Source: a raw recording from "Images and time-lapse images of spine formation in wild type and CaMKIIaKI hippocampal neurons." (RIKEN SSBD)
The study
The authors ask how the kinase activity of CaMKIIalpha and the small GTPase Rap1 regulate dendritic spines of mouse hippocampal neurons.

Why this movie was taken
It is one of six Rap1 sensor movies, three with the CaMKII inhibitor KN93 (this one) and three with its inactive analogue KN92, made to compare the two treatments. It shows dendrites and spines in a dissociated culture (16-21 days in vitro, 37 C) expressing the FRET sensor Raichu-Rap1, by confocal time-lapse. KN93 (probably 10 µM) was added 30 min before imaging, so there is no untreated baseline; no stimulus during the movie is recorded. Single panel. Colour is the background-subtracted YFP/CFP ratio in steps, inferred as dark blue (low Rap1 activity), light blue, cyan, green, yellow, orange, red, magenta, white (high). There is no colour bar; the range, and whether it is shared between movies, is unknown. Black is outside a CFP-threshold mask, so thin or dim processes can falsely break or vanish, and edge ratios are noisy. 13 frames, 30 min apart according to the archive (0 to 6 h, unconfirmed; no printed clock); 0.0932 µm per pixel, field about 48 µm wide. Any projection or alignment is not recorded.

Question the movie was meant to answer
With CaMKII inhibited, what do the Rap1 sensor ratio and the shape and number of spines do over hours, if anything, and where along the dendrites?

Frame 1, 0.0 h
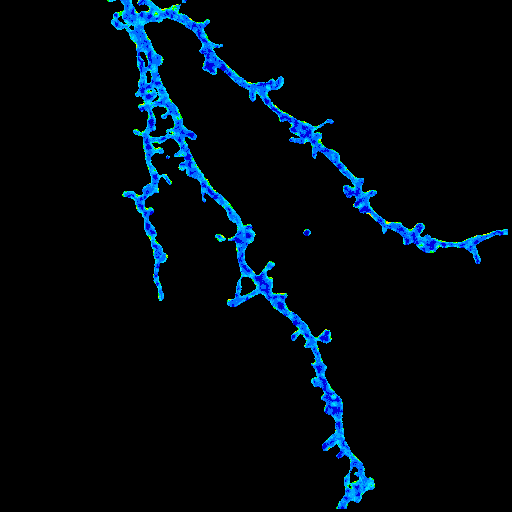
These are dendrites of a hippocampal neuron in culture, carrying the spines that normally receive most of its excitatory synapses. In other work, glutamate opens NMDA receptors, and the entering calcium loads calmodulin and activates CaMKII, which supports spine growth and retention. Rap1 is switched on by exchange factors and off by GAPs such as SynGAP, itself a CaMKII substrate. Active Rap1 has been linked to thinner spines and AMPA receptor removal. Raichu-Rap1 gives a higher YFP/CFP ratio when its Rap1 binds GTP, so it reports the local balance of these regulators. KN93 blocks calmodulin's activation of CaMKII, and the movie asks how Rap1 activity and spines behave over hours without it.

Thirty minutes into the drug, the arbor is intact: three long branches bear stubby protrusions, headed spines and a few thin, filopodium-like ones. Rap1 activity reads low throughout, with only fine mottling; spine heads are no higher than the shafts, and the scattered higher values along the borders are probably edge noise. One spine head appears detached beside the middle branch, probably because its neck is too dim for the mask. Without an untreated baseline, this low state cannot be credited to KN93.

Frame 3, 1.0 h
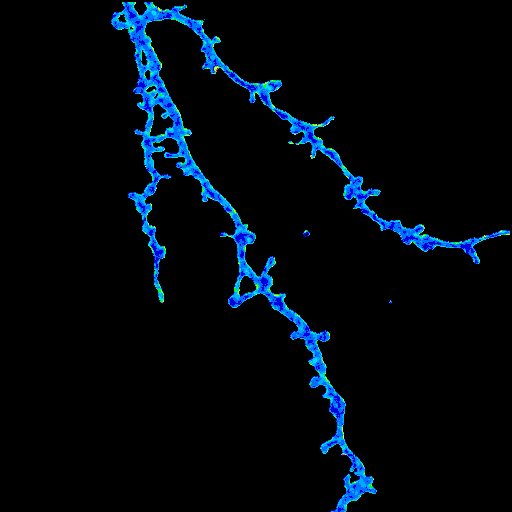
The dendrites keep their overall form and low Rap1 activity through the first hour of imaging, while individual spines remodel. Along the middle branch, the process where two thin arms meet swells into a rounded head by 0.5 h and keeps it at 1.0 h. Farther out, one stubby protrusion becomes more clearly headed, while a large-headed spine nearby looks smaller. Such opposing changes suggest local actin turnover, which probably continues with CaMKII inhibited, rather than a uniform loss of spines; tilting in and out of focus could explain some of them.

The seemingly detached head beside this branch now joins it through a thin neck, supporting the earlier masking explanation. A second isolated spot, between the two closely spaced branches, likewise becomes the tip of a thin spine, so it should not be counted as newly formed. The sensor ratio shows no sustained rise in the remodelled heads or shafts, so these shape changes have no resolvable Rap1 counterpart.

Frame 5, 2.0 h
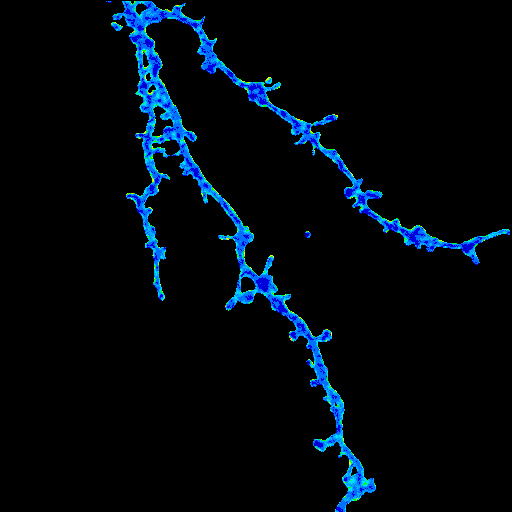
Spines keep remodelling between 1 and 2 h, and the changes still go both ways, so CaMKII inhibition is not causing a general collapse. On the outer branch, what looks like one large head at 1.5 h encloses a small gap, as it did at 0.5 h, and by 2.0 h it has resolved into a slim process and a small separate spot. It was probably two neighbouring spines that touched or overlapped rather than one broad protrusion. The short stub opposite merges with the adjoining shaft, which looks thicker; the stub probably lies against the shaft, so this need not mean that a spine was retracted into it. Farther along, a thin, filopodium-like process thickens toward its tip; its break at 1.5 h was probably a dim neck.

On the middle branch, the rounded head where two arms meet sends out a short finger by 1.5 h that persists, so that head was a transient shape. More distally, one spine head shrinks while another protrusion becomes headed. Such local reversals probably reflect actin turnover.

Rap1 activity stays low throughout, even in the thickened shaft, and the high ratio at the separate spot is probably edge noise.

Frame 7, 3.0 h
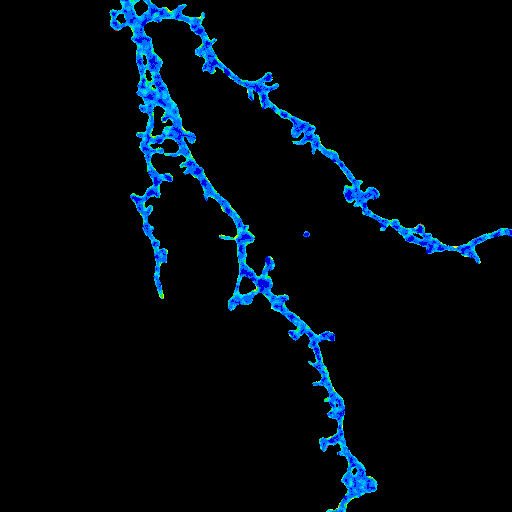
Between 2 and 3 h the neuron withdraws one thin protrusion while others enlarge, so spine turnover continues with no net collapse under CaMKII inhibition. On the outer branch, the long filopodium-like process shortens to a broad-based, pointed stub by 2.5 h and is gone by 3.0 h. That sequence suggests retraction, probably by actin disassembly, though tilting out of focus remains possible. A distal neighbour on the same branch rounds into a head. On the middle branch, the thin process above the two-armed loop broadens at its tip by 2.5 h and keeps a head at 3.0 h, while a spine farther out loses its rounded head.

The thickened outer shaft slims again by 2.5 h as its opposite stub reappears, and the separate spot rejoins as the tip of a spine beside the slim process. Two spines now stand side by side there, which fits an earlier overlap and means that neither was lost.

Rap1 activity stays low in both growing and shrinking protrusions, so neither change has a resolvable Rap1 signature at this sampling.

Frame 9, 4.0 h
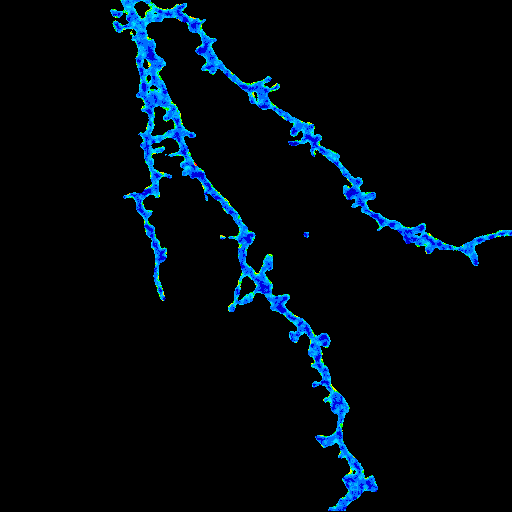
Several spine heads slim between 3 and 4 h, but others keep or gain volume, so the neuron is still reshaping its spines rather than losing them under CaMKII inhibition. On the short inner branch, one headed spine becomes a pointed process by 3.5 h, while a blunt neighbour stretches into a thin finger through 4.0 h. On the outer branch, one head narrows by 3.5 h and a large one shrinks by 4.0 h. On the middle branch, by contrast, an elongated side spine rounds into a compact head by 3.5 h and keeps it. Local actin assembly and disassembly could explain this mix, though focus or dimming could exaggerate the slimming.

The inner branch tip carries a thin, bulb-ended extension about 2.8 µm long at 3.5 h that is gone at 4.0 h. It resembles a probing terminal filopodium, though a dim continuation may briefly have cleared the mask. Also at 3.5 h the two arms of the middle-branch loop almost part: one carries the finger, the other ends bluntly, and they meet again at 4.0 h. They are probably two protrusions that touch or overlap. Likewise, two spines facing each other from the inner and middle branches join at 3.5 h and stand apart at 4.0 h. A thin middle-branch process breaks, probably at a dim neck.

Rap1 activity stays low in slimming and rounding spines alike; at 3.5 h the arbor reads lower only along its outermost edge, where the ratio is noisy.

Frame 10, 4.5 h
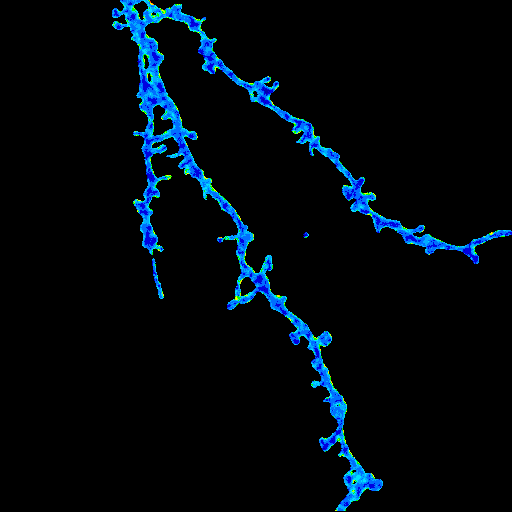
The inner branch redistributes volume while its spines keep remodelling under CaMKII inhibition. Its lower shaft thickens from about 0.8 to 1.3 µm, carries a small headed side spine, and tapers abruptly to a thin tip segment that is cut off, probably by the mask. The area gained by the shaft roughly matches that lost toward the tip, as it would if cytoplasm shifted along the shaft, though focus could contribute. Just above, the long pointed process shortens to a blunt stub, while higher up a short stub extends into a thin finger.

Elsewhere heads become more compact: on the distal middle branch a broad, pointed spine and the large terminal spine both round up, consistent with local actin rearrangement. An elongated outer-branch spine shortens to a point. The broken middle-branch process is continuous again and ends in a head, confirming masking there.

The two facing spines between the inner and middle branches stay apart.

Rap1 activity remains low in growing, rounding and shrinking spines, without a sustained local rise.

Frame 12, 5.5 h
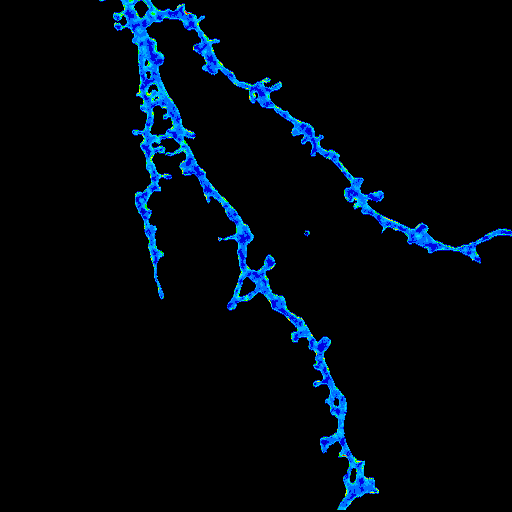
Spines continue to exchange shapes under CaMKII inhibition, with no net collapse. On the inner branch, the pointed process that had shrunk to a stub at 4.5 h is thin and extended again at 5.0 h, reaching about 1 µm from the shaft at the same site, and is gone by 5.5 h, leaving only a rounded shaft bulge. A site that had borne a protrusion since 0 h is now empty, probably after actin disassembly, though a focus shift could also hide it.

On the outer branch, a stubby spine is thin and pointed at 5.0 h, then carries a clear head on a neck at 5.5 h. On the middle branch, the elongated process above the two-armed loop rounds into a head, while the large-headed spine farther out becomes broad and stubby and the terminal spine loses its rounded head.

The inner shaft slims and rejoins its tip by 5.0 h, so the gap was a dim stretch below the mask. The shaft's thickening and the tip's thinning largely reverse together, which fits cytoplasm moving back as well as a change of focus. The facing spines between the inner and middle branches touch again at 5.5 h, supporting two separate spines.

Rap1 activity stays low in both enlarging and slimming spines.

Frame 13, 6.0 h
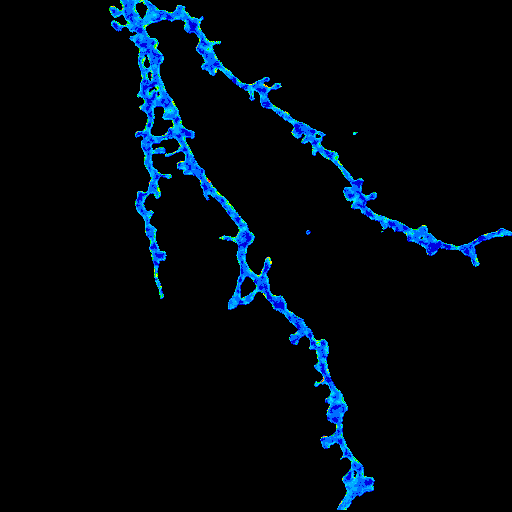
Spine remodelling continues to the end of the movie, and this last interval favours slimming. On the middle branch, the spine above the two-armed loop loses the round head it had at 5.5 h and becomes a finger, so that head was short-lived. Farther out, a broad-headed spine flattens toward the shaft. A large outer-branch head shrinks on its neck, while a pointed distal stub there lengthens into a finger. Conversely, a small stub near the inner branch tip fills out. Actin turnover within heads probably drives these changes, with focus contributing. The gap in the distal middle shaft fills in, probably because a spine and shaft now overlap or clear the mask.

Rap1 activity remains low; higher values at the slimmed finger's tip and along the thin inner tip are probably edge noise. Over 6 h, the neuron keeps its arbor and most spines without a sustained Rap1 rise, but only the KN92 movies can show whether CaMKII inhibition matters.

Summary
Dendritic spines hold excitatory synapses, and their actin scaffolds assemble and disassemble continually. In other work, calcium/calmodulin-activated CaMKII supports spine growth and retention, while activating the Rap1 exchange factor EPAC2 shrinks spines (PMC6639166). Here KN93 was added 30 minutes before imaging. At 0 h the three branches carried headed, stubby and thin protrusions, and Raichu-Rap1 reported low activity throughout. Over the next 6 h (nominal times) the neuron kept its arbor and most spine sites while reshaping individual spines in both directions. On the outer branch, a long filopodium-like process thickened by 2 h, became a stub by 2.5 h and was gone by 3 h. On the middle branch, the spine above the two-armed loop gained a head by 3 h, rounded again at 5.5 h and was a finger at 6 h. On the inner branch, a terminal extension about 2.8 µm long appeared only at 3.5 h, and a side protrusion present from 0 h shortened at 4.5 h, re-extended at 5 h and was gone at 5.5 and 6 h. Slimming was most evident in the last interval. Rap1 activity stayed low; the apparent arbor-wide dip at 3.5 h lay only in the noisy outermost edge.

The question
The movie answers this partly. With KN93 present, the sensor ratio shows no sustained rise or spine-specific change from 0 to 6 h; higher values sit mostly at edges and thin tips, where the ratio is noisy. Spine shape changes on all three branches, with both growth and shrinkage (compare 0, 2, 4 and 6 h). Number shows no obvious net fall, but masking and focus prevent a reliable count. The clearest losses are the outer-branch process, absent from 3 h, and the inner-branch side protrusion, absent from 5.5 h. In two KN92 movies (3 and 4 h long), dendrite and spine outlines change by a similar fraction between frames (23-39%, against 22-37% in the three KN93 movies), a figure that includes mask and focus noise. Their ratio colours overlap, and slow drifts differ between movies of one treatment. So few movies, with an unknown shared scale and no untreated baseline, show no clear KN93 effect and cannot exclude one.

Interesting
1. Spine sites can outlast head shapes. The middle-branch side spine whose neck breaks in the mask at 0 and 4 h keeps its place at 0, 2, 4, 4.5 and 6 h while its head varies. Stable adhesion or a presynaptic partner may anchor it. Moderate confidence; test with a volume marker in z-stacks plus PSD-95 and bassoon labels.

2. The two-armed loop on the middle branch almost opens at 3.5 h, when one arm carries the terminal finger and the other ends bluntly, and it is closed in every other frame. It is therefore probably two protrusions that meet, by adhesion, a shared axonal partner or mere overlap in projection. Low confidence in real contact; test with super-resolution or electron microscopy.

3. Protrusions cluster at thickened dendritic segments separated by smooth, thin stretches, notably along the outer branch, and this pattern persists to 6 h. It could reflect clustered inputs, local organelle stores or mild dendritic beading. Moderate confidence in the pattern, low in its cause; test by labelling presynaptic terminals, mitochondria and ER, and compare KN92 and untreated neurons.

